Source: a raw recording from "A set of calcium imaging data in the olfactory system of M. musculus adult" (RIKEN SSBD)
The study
The authors use in vivo two-photon GCaMP imaging of sensory neurons, their axon terminals in the olfactory bulb, and mitral/tufted cells, comparing activity during nasal airflow and during odors at several dilutions.

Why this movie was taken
It is one of many recordings, collected to compare airflow patterns and odor dilutions; it was not chosen for what it shows and may be uneventful. It films mitral/tufted cells in the olfactory bulb (dendrites in glomeruli, inferred) with GCaMP (variant not recorded), which brightens when calcium rises. Valeraldehyde 1:1000 and continuous nasal airflow are inferred from file labels; the odor itself may be pulsed. A companion recording uses periodic airflow. Both panels show the same 509 x 24 µm strip (0.66 µm per pixel, enlarged 3x). Top: fluorescence in gray, fixed contrast, lightly smoothed. Bottom: dF/F against the mean of 41-46 s, 4 µm blur: black no change, red +30%, yellow +80%, white +150% or more, blue -25%, cyan -50%. There are 188 frames, 0.106 s apart, each the mean of 3 scans, covering 41.0-60.8 s of a 315 s recording. Stimulus times are not recorded; the first of six odor presentations is inferred to start at about 48 s. No motion or bleaching correction; detector offset not subtracted.

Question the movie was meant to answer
Does the calcium signal change around the inferred odor time under continuous airflow, and if so where, when and in which direction?

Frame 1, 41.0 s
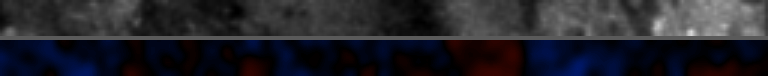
Mitral and tufted cells are the output neurons of the olfactory bulb. Each typically sends one apical dendrite into a single glomerulus, where its tuft receives glutamate from sensory axons that share one odorant receptor. Depolarization opens calcium channels and NMDA receptors, and GCaMP reports the resulting calcium rise. Periglomerular and short-axon cells inhibit the tufts, and granule cells inhibit the lateral dendrites, so an odor can excite some glomerular outputs and suppress others. In other work, airflow alone also drives many sensory neurons, which respond to mechanical pressure. The experiment therefore asks how valeraldehyde changes output activity that steady airflow may already be shaping.

The strip crosses several patches of labelled neuropil, tens of micrometres wide and separated by dimmer gaps, probably the dendritic tufts of neighbouring glomeruli. Resting fluorescence is highest in the patch at one end, which could mean more indicator, more dendrite in focus or higher resting calcium.

The system is at baseline, about 7 s before the inferred odor. One patch roughly 50 µm wide sits modestly above its own 41–46 s mean while its neighbour sits slightly below, suggesting that glomerular outputs fluctuate separately before odor. A single frame cannot exclude noise or slight tissue movement.

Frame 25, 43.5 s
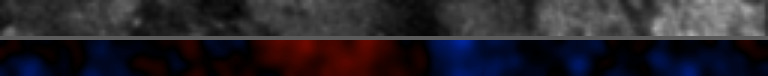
The mitral and tufted tufts are still at baseline, and their calcium rises and falls glomerulus by glomerulus with no lasting trend. The patch that was raised at 41.0 s is now below its mean, while the neighbour across the dim gap, about 90 µm wide, has risen modestly. In between, the patches at the two ends of the strip rose at different times, and most of these swings faded or reversed within about half a second.

The changes often fill one patch and stop near its edge, which makes pixel noise a weaker explanation than the first frame allowed. Resting structure stays in place, so sideways drift is unlikely, though small focus shifts remain possible. Sister cells sharing a glomerulus probably fluctuate together because they share sensory input and, in other work, gap junctions and glutamate spillover. The opposite signs next door could reflect inhibition between glomeruli, but one pairing could be chance. Any odor response must exceed or outlast these swings.

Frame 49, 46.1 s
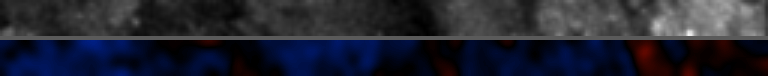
The mitral and tufted tufts are still at baseline, about 2 s before the inferred odor. The wide glomerular patch lost its rise by 44.0 s, and its depressed neighbour recovered by then, rose slightly at 44.8 s and settled again. The wide patch stayed near its mean during that later rise, so the opposite signs at 43.5 s look less like steady inhibition between the two and more like coincidence or a passing interaction.

At 46.1 s, several patches sit slightly below their means together, while the brightest end patch does not. A shared dip could reflect a brief drop in common drive, such as airflow-evoked sensory input or centrifugal modulation. It is faint, however, and a small focus shift could mimic it. The rise beside the brightest patch straddles that patch's edge, which also fits slight tissue movement. Only persistence would make this dip a change of state.

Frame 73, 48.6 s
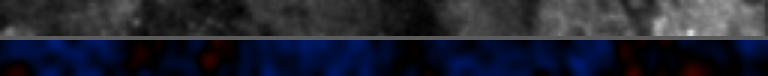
The mitral and tufted tufts show no sustained odor response yet, although the inferred onset at about 48 s has just passed. Their shared dip at 46.1 s had largely faded by 47.4 s, so it was not a change of state. At 47.8 s, the wide patch and the dim end patch rose slightly together. By 48.2 s the wide patch had fallen back while the end patch stayed raised, and by 48.6 s several patches were faintly below their means again, the brightest one much less so.

A recurring shared dip could come from fluctuating common input, but breathing or pulse shifting the focus would fit equally well. The strongest local rise, about 30 µm across at 48.2 s in the patch beside the brightest one, was gone by 48.6 s. It could be brief activity in a few dendrites, but a small bright process there comes and goes, so focus could also explain it. Odor may not have reached the receptors yet, or these glomeruli may respond weakly.

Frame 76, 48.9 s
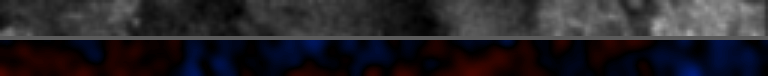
The mitral and tufted tufts stayed mostly slightly below baseline through 48.8 s. By 48.9 s, calcium had risen faintly in two separated places: the dim end patch and the narrower patch across the dim gap from the wide one. The wide patch recovered only unevenly, while the brightest patch dipped a little. The switch took about one frame, which is plausible for a calcium rise during a burst of sensory input, and selective recruitment of some glomeruli is what the start of an odor response could look like.

The evidence is weak, though. The rise is no larger than the baseline swings and appears in only one frame. At the dim end it spills past the patch edge into the gap, and in the narrower patch it fills mainly one side of the strip. A focus shift or noise could do the same. If valeraldehyde is driving these tufts, their calcium should keep climbing or stay raised over the next few frames.

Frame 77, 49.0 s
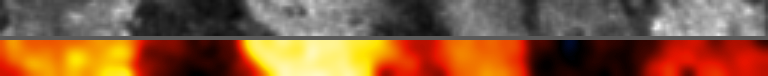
The mitral and tufted tufts have entered a strong, glomerulus-selective response. Within one frame, calcium rises by over 100% in much of the wide patch, about 50–80% in the dim end patch, nearer 50% in the narrower patch and about 30% in the brightest one. The patch beside the brightest stays near baseline. The wide patch was flat at 48.9 s yet now leads, so the faint map then was not a reliable preview, and weak responsiveness is ruled out.

Valeraldehyde has probably reached the receptors about 1 s after the inferred onset, so sensory axons release glutamate onto several glomeruli nearly together. Sister tufts would depolarize jointly, explaining patch-filling rises with steep borders. The silent neighbour may lack a matching receptor or be inhibited. The dim gap beside the wide patch also rises by about 35%, which could be sparse dendrites crossing it or light from active tufts out of focus. Unshifted borders and a spared patch argue against tissue movement, but a pressure step at odor switching could also excite these inputs. The brightest patch's high resting fluorescence may understate its absolute rise.

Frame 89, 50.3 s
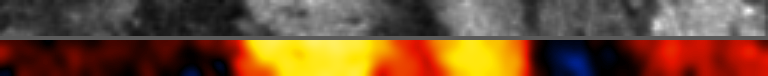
The mitral and tufted tufts have moved from a nearly joint onset into a rhythmic response whose phase differs between glomeruli. The wide patch stays above 150% from 49.2 to 50.1 s, yet within that range it still peaks twice, at 49.3 and 49.9 s, then drops to roughly 85–90% by 50.3 s. The dim end patch peaks with it, near 110% both times, sags to about 40% between and is almost at baseline by 50.3 s. The brightest patch also peaks twice, near 70% at 49.3 s and 60% at 50.0 s. The narrower patch runs about half a cycle behind: it peaks near 87% at 49.6 s, sags below 60% and returns to about 75% by 50.2–50.3 s.

The earlier "silent" neighbour is better called late and weaker. It reaches about 35% near 49.5 s across its width, so the bright process inside it does not account for the rise.

Peaks about 0.6 s apart match the artificial sniffs of the companion recording, and no such rhythm precedes the odor here. Odor arriving in pulses therefore fits better than breathing, though two cycles prove little. The narrower patch's opposite phase probably reflects slower receptor input or inhibition between pulses, and uniform focus movement could not produce it.

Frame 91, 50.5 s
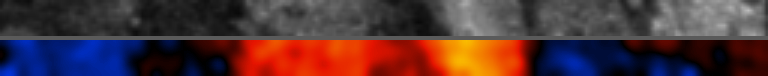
The mitral and tufted tufts are now losing calcium together, though at different rates. The wide patch falls from about 85% to 35% above baseline in 0.2 s. The narrower patch drops only from about 75% to 50–55%, while the brightest patch returns almost to baseline. So fast a fall suggests that sensory drive has dropped sharply, letting pumps and exchangers clear calcium while GCaMP releases it. The narrower patch peaked later, so its slower decline probably means its input is outlasting the others'.

The dim end patch falls below baseline, to roughly −15% across most of its width, and the weak neighbour stays about 8% low. Calcium this low could reflect inhibition by periglomerular or granule cells, or loss of airflow-driven resting activity. A focus shift could add to it, and one or two frames do not establish suppression.

A 0.6 s rhythm predicted a third peak near 50.5 s in the wide and dim end patches. None appears. If each peak marked a pulse of odor, delivery has probably ended; regular breathing under steady odor should have produced another.

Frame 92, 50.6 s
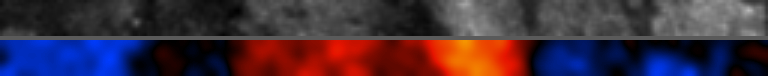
The mitral and tufted tufts keep losing calcium, and the glomeruli now split into those still recovering from excitation and those below baseline. The wide patch drops again, to about 20%. From 85% to 20% in about 0.3 s looks like calcium clearance and indicator unbinding with little new input. The narrower patch falls only to about 40–45%, strongest in its core. If its cells clear calcium at similar rates, some sensory drive is probably continuing there, although stronger buffering could also slow it.

The dim end patch deepens to about −20%, and its steady fall over successive frames makes flicker less likely. The weak neighbour stays low, and part of the brightest patch now joins it. The sharp change of sign across the narrow gap beside the narrower patch fits glomerulus-specific inhibition, or loss of airflow-driven resting activity, better than uniform focus movement. If inhibition is responsible, these dips should outlast the neighbours' decay.

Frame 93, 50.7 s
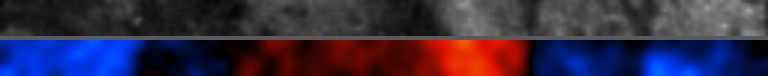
The mitral and tufted tufts are clearing the last of the excitation while the below-baseline state spreads. The wide patch has fallen to about 10%. Its excess calcium signal has lost a third or more with each frame since 50.3 s, halving in roughly 0.15 s, as expected if pumps, exchangers and GCaMP unbinding proceed with almost no new input. The narrower patch loses about 12 points, to near 30%, a smaller fraction, so weak continuing drive or slower clearance still fits.

The dim end patch sinks a little further, to about −22%, already deeper and more sustained than the baseline swings. The dip in the brightest patch now covers most of its width, deepest near the weak neighbour, and the gap beside the dim end patch darkens faintly. This spread makes purely glomerulus-specific inhibition less convincing: a shared loss of airflow-driven activity, broad inhibition or some focus change could contribute. A shared cause predicts that the wide patch will also undershoot.

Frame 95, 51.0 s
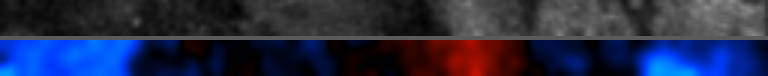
The mitral and tufted tufts have nearly finished clearing odor-evoked calcium, but suppression persists in selected glomeruli. The wide patch reaches baseline, with only scattered faint dips, so the predicted undershoot has not clearly appeared there. The narrower patch falls from about 30% to 15% in two frames. It now loses close to a third of its excess per frame, against about a sixth at 50.4–50.5 s, which probably means that any lingering sensory drive is ending, though growing inhibition could also contribute.

The dim end patch deepens to about −30%, now low for about half a second, and stops sharply at a gap that is almost at baseline. The brightest patch deepens to about −30% beside the weak neighbour, which itself stays only slightly low. These dips have outlasted the wide patch's decay, as inhibition predicted, but glomerulus-specific loss of airflow-driven input fits equally well. Because the wide patch settles at baseline while others sink further, a uniform shared cause or focus shift now looks less likely.

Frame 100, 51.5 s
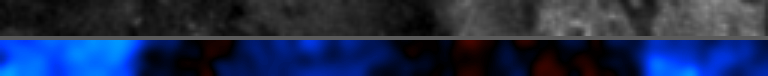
The mitral and tufted tufts have finished clearing the odor-evoked calcium, and suppression now includes a glomerulus that was strongly excited. The narrower patch falls from about 15% to near baseline by 51.3 s and then levels off, so its lingering drive has probably ended. The wide patch slips to roughly −10% across most of its width from 51.2 s and stays there. This dip is shallow, but its spread and persistence make flicker less likely.

The undershoot I called absent at 51.0 s was therefore probably delayed, perhaps masked by residual calcium, which revives a shared contribution. Sensory adaptation that lowers airflow-driven input, or lasting local inhibition, could provide it.

The dim end patch holds near −30%, about a second after its dip began, and the brightest patch remains lowest beside the weak neighbour. That neighbour instead returns to about baseline, with faint rises near changing bright processes where focus may contribute. Unequal recovery still argues against a uniform cause alone.

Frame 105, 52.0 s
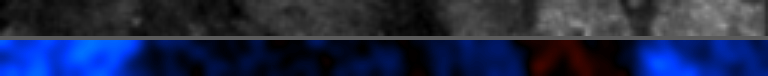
The mitral and tufted tufts are still suppressed in two glomeruli while the others hover near baseline, and the deepest suppression is just starting to ease. The dim end patch held near −32% until about 51.5 s, then lifted to about −26% by 52.0 s, still stopping at its edge. A tuft held this far below rest for 1.5 s needs continuing inhibition or a sustained loss of airflow-driven input, since calcium clearance alone should not keep it there; the slow easing suggests that whichever acts is fading.

The wide patch eases from about −10% to nearly baseline by 52.0 s, so its undershoot was brief. The narrower patch, which lost its excitation later, turns faintly negative from 51.8 s. That order could reflect adaptation following each glomerulus's own excitation, but these last dips are small.

The weak neighbour rises faintly in the last two frames, too little to call a response. The brightest patch remains lowest in the same part beside it, though it too eases slightly, perhaps marking locally inhibited dendrites, though a lasting focus offset could contribute.

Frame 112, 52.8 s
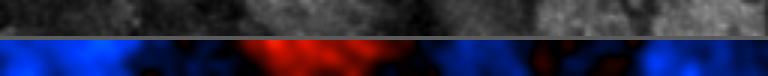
The mitral and tufted tufts of the wide patch are becoming active again while other glomeruli stay below baseline. Calcium there starts climbing around 52.1 s, pauses near 5%, then rises faster after 52.4 s to about 20% by 52.8 s. This climb over more than half a second contrasts with the one-frame jump at odor onset, so cells are probably being recruited gradually rather than by one synchronous volley. Renewed sensory input, release from inhibition or a spontaneous burst would all fit. The rise fills this one glomerulus while its neighbours do not follow, making a focus shift unlikely, but only persistence would separate it from baseline swings.

The narrower patch has stayed about 10% below baseline since 52.1 s, so its dip now looks more like real, weak suppression than the flicker I allowed. The dim end patch continues its slow recovery, to about −22%, and the brightest stays near −14%. The weak neighbour's faint rise ends by 52.5 s, so it shows no lasting response.

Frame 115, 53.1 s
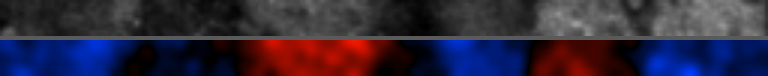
The mitral and tufted tufts of the wide patch are holding their renewed activity, and the dim end patch's escape from suppression quickens. The wide patch stays near 15–20% across its width, which makes a brief spontaneous burst less likely and suggests continuing sensory drive or a lasting release from inhibition. It remains well below the odor peak.

The dim end patch rises from about −22% to −12%, mostly between 52.9 and 53.0 s, a step on top of the slow easing that began near 51.5 s. Inhibition may be fading or airflow-driven input returning; recovery spread over more than a second is unlikely to be flicker.

The weak neighbour climbs to roughly 10% by 53.1 s, over most of its width, so its activity had not simply ended at 52.5 s. A process brightening inside it leaves local focus change possible. The narrower patch on one side and the brightest on the other stay low, so these outputs are changing glomerulus by glomerulus rather than through one shared rebound.

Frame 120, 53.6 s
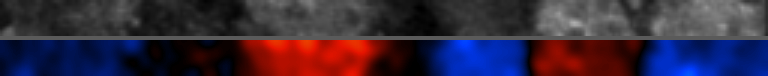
The mitral and tufted tufts are settling into opposing states: two glomeruli stay active while the narrower patch between them becomes more suppressed. The wide patch edges up to about 25–28% and has now held its renewed activity for nearly a second, so lasting drive or release from inhibition fits better than a spontaneous burst.

The weak neighbour stays about 13–17% raised almost edge to edge. A short process inside it peaks at 53.3–53.4 s and fades, yet the surrounding tuft remains raised, so that process alone cannot explain the rise.

The narrower patch eases briefly near 53.2 s, to about −9%, then falls to nearly −20%. Inhibition recruited by its active neighbours is one possible cause; reduced sensory input is another. The brightest patch eases and dips again with similar timing, hinting at shared input or slight focus change. The dim end patch holds near −13% and weakens further to about −7% in the latest frame, so it alone of the low patches is clearly recovering.

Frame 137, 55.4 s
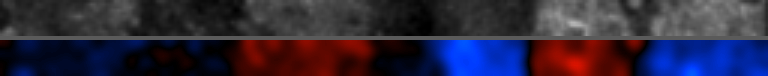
The mitral and tufted tufts of the wide patch are losing their renewed activity while the narrower patch stays suppressed. The wide patch peaks near 30% at 54.0 s, then slips unevenly to about 10% by 55.4 s. This decline takes over a second, whereas its signal halved in roughly 0.15 s after the odor peak. Calcium clearance is therefore not the limit; sensory drive is probably waning or inhibition slowly returning.

The narrower patch deepens slightly, from about −17% to −22%, as the wide patch fades. That weakens my suggestion that the wide patch's activity drives this inhibition, although the weak neighbour on its other side is still active. Reduced airflow-driven input now fits at least as well.

The weak neighbour stays near 15–20%. A short process inside it brightens by 54.2 s, stays near its brightest at 54.8–55.2 s and partly fades, either from activity in one dendrite or from focus. The brightest patch remains low, near −15%, while the dim end patch moves from about −9% to −4%, so its recovery is slow but lasting.

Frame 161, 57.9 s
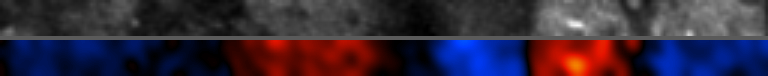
The mitral and tufted tufts have settled into a lasting, glomerulus-specific pattern rather than all returning to baseline. The wide patch's decline has stalled: it recovers to about 20% near 56.2 s, dips to 9% at 57.1 s and is back near 15% by 57.9 s. The narrower patch stays around −20%, now for over four seconds. Opposite offsets held this long fit a reset balance between airflow-driven input and local inhibition. Bleaching should dim all the tissue, yet the dim gaps stay at baseline, so it can explain little of the low patches; a slow focus change remains possible.

The weak neighbour remains raised, and its strongest signal, about 50–60% at 56.7 and 57.9 s, centres on the short process. The tuft around it rises and falls too, by smaller amounts, and a small spot inside the suppressed brightest patch brightens at the same two moments. Shared pulses of input could do this, but slight focus movement is possible, so those peaks are not firm evidence of stronger output.

The dim end patch hovers between baseline and about −9%, ending near −7%. Its recovery from −32% has therefore held, though it remains slightly incomplete.

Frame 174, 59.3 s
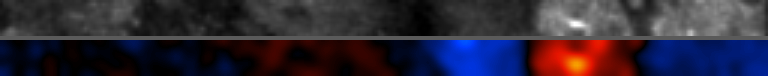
The mitral and tufted tufts keep their opposite offsets, but the two raised glomeruli are less steady than the settled pattern I described at 57.9 s. The wide patch and the weak neighbour dip together to about 5% near 58.6 s and recover to about 13–14% by 58.9 s, as a brief drop in shared input would produce. They then part: the neighbour climbs to about 25% while the wide patch falls to about 4% by 59.3 s. Its renewed activity may be fading, but it recovered from a similar dip moments earlier.

The neighbour's swing fills most of its width, though the short process swings most, to about 60% near 58.1 and 59.3 s. Peaks roughly 1.3 s apart since 56.7 s suggest slow rhythmic input, though three peaks are few and earlier ones were irregular. Focus movement could make the process flicker, but the dim end and narrower patches do not swing with it, so activity in this tuft is at least as likely.

The narrower patch stays near −20% throughout, so its suppression does not track its neighbours' swings. The brightest patch stays low, while the dim end patch hovers just under baseline, touching it near 58.4 and 59.3 s.

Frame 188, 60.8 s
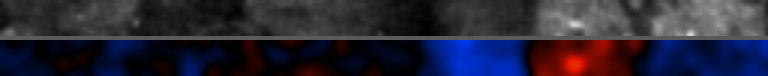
The mitral and tufted tufts end the recording with the narrower patch still suppressed and the weak neighbour still raised, while the wide patch has drifted back to baseline. The wide patch regains only 5–9% around 59.6–60.2 s, then fades to zero by 60.8 s, so its renewed activity has probably been running down since about 59 s.

The weak neighbour sinks to about 5% at 60.4 s and climbs to nearly 20% at 60.7 s, with its short process near 35%. That rise comes close to when a 1.3 s rhythm was due, but a smaller one at 60.0 s breaks the pattern, so irregular input fits as well.

The narrower patch eases to about −10% at 60.1–60.2 s, then returns to about −17%. The brightest patch has eased to near −7%, and the dim end patch is only slightly low.

Overall, calcium jumps in selected glomeruli at 49.0 s, about 1 s after the inferred onset, then decays into suppression or weak, prolonged activity. Valeraldehyde probably caused the jump. The slow offsets are less certainly linked to it; their opposite signs and partial recovery argue against bleaching as the main cause, though focus change could contribute.

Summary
Mitral and tufted cells carry the olfactory bulb's output. Each glomerular tuft sums glutamate from sensory axons sharing one receptor with inhibition from local interneurons, and GCaMP reports the resulting calcium. From 41.0 to 48.9 s, the tufts showed only small, transient swings, mostly patch by patch. At 49.0 s, calcium jumped within one frame in four of five presumed glomeruli, most strongly in the wide patch, which stayed above 150% from 49.2 to 50.1 s. The fifth rose later and less, to about 35%. The four strong responders each peaked twice, about 0.6 s apart, with the narrower patch half a cycle behind. Calcium then fell at different rates: the wide patch reached baseline by 51.0 s, the narrower patch by about 51.3 s. The dim end patch dropped to about −32% by 51.5 s and recovered steadily to within a few percent of baseline, while the brightest patch fell to about −22% and recovered only partly. From 52.1 s, the wide patch became weakly active again, peaking near 30% at 54.0 s and fading to baseline by the end. From about 53 s, the late, weak neighbour stayed raised while the narrower patch sank to about −20%.

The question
Partly answered. Calcium clearly changes near the inferred odor time. Frames up to 48.9 s show no sustained change, and 49.0 s shows a steep, patch-filling increase, about 1 s after the inferred onset. Its direction later depends on the glomerulus: by 51.0 s the narrower patch is still raised while both end patches are below baseline, and by 53.1 s the wide patch and the weak neighbour are raised beside a suppressed narrower patch. Valeraldehyde is the likely cause of the jump, but without stimulus times or a blank, a pressure step at odor switching cannot be excluded. The companion recording with periodic airflow shows what appear to be the same glomeruli. There every tuft follows the 0.6 s artificial sniffs before odor, a rhythm absent here, so continuous flow removes sniff-locked activity. The odor jump comes at nearly the same time, but the narrower patch reaches only about 30%, against nearly 90% here. With one recording of each, this difference is a lead rather than a result.

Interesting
1. The narrower patch switched from excitation to suppression lasting about nine seconds, while the patches on either side were raised for much of that time. Sensory adaptation or local inhibition could cause this. I am fairly confident of the sign change. Bleaching alone is unlikely, since the gaps stayed at baseline and other patches rose or recovered, but focus change is not excluded. Imaging axon terminals in the same glomeruli, with a reference dye and GABA receptor blockers, would separate input loss, inhibition and drift.

2. The wide patch regained activity gradually from 52.1 s, after its fast decay. A late rise at the same time appears in the companion recording, so a link to the odor is now moderately likely. Other work finds lasting responses after odor offset in mouse mitral and tufted glomeruli and suggests release from inhibition, but mostly in glomeruli other than those the odor excited [PMC13066794]; this patch was excited by both phases. Varied odor duration with recorded valve times would test it.

3. The two peaks 0.6 s apart match the artificial sniff interval of the companion, which also shows two main odor peaks and then a decline although its sniffs continue. Two pulses of odor fit better than breathing. The narrower patch lags half a cycle in both recordings, so its phase is probably a property of that glomerulus, set by receptor input or inhibition. Valve times, respiration recording and changed pulse intervals would test this.

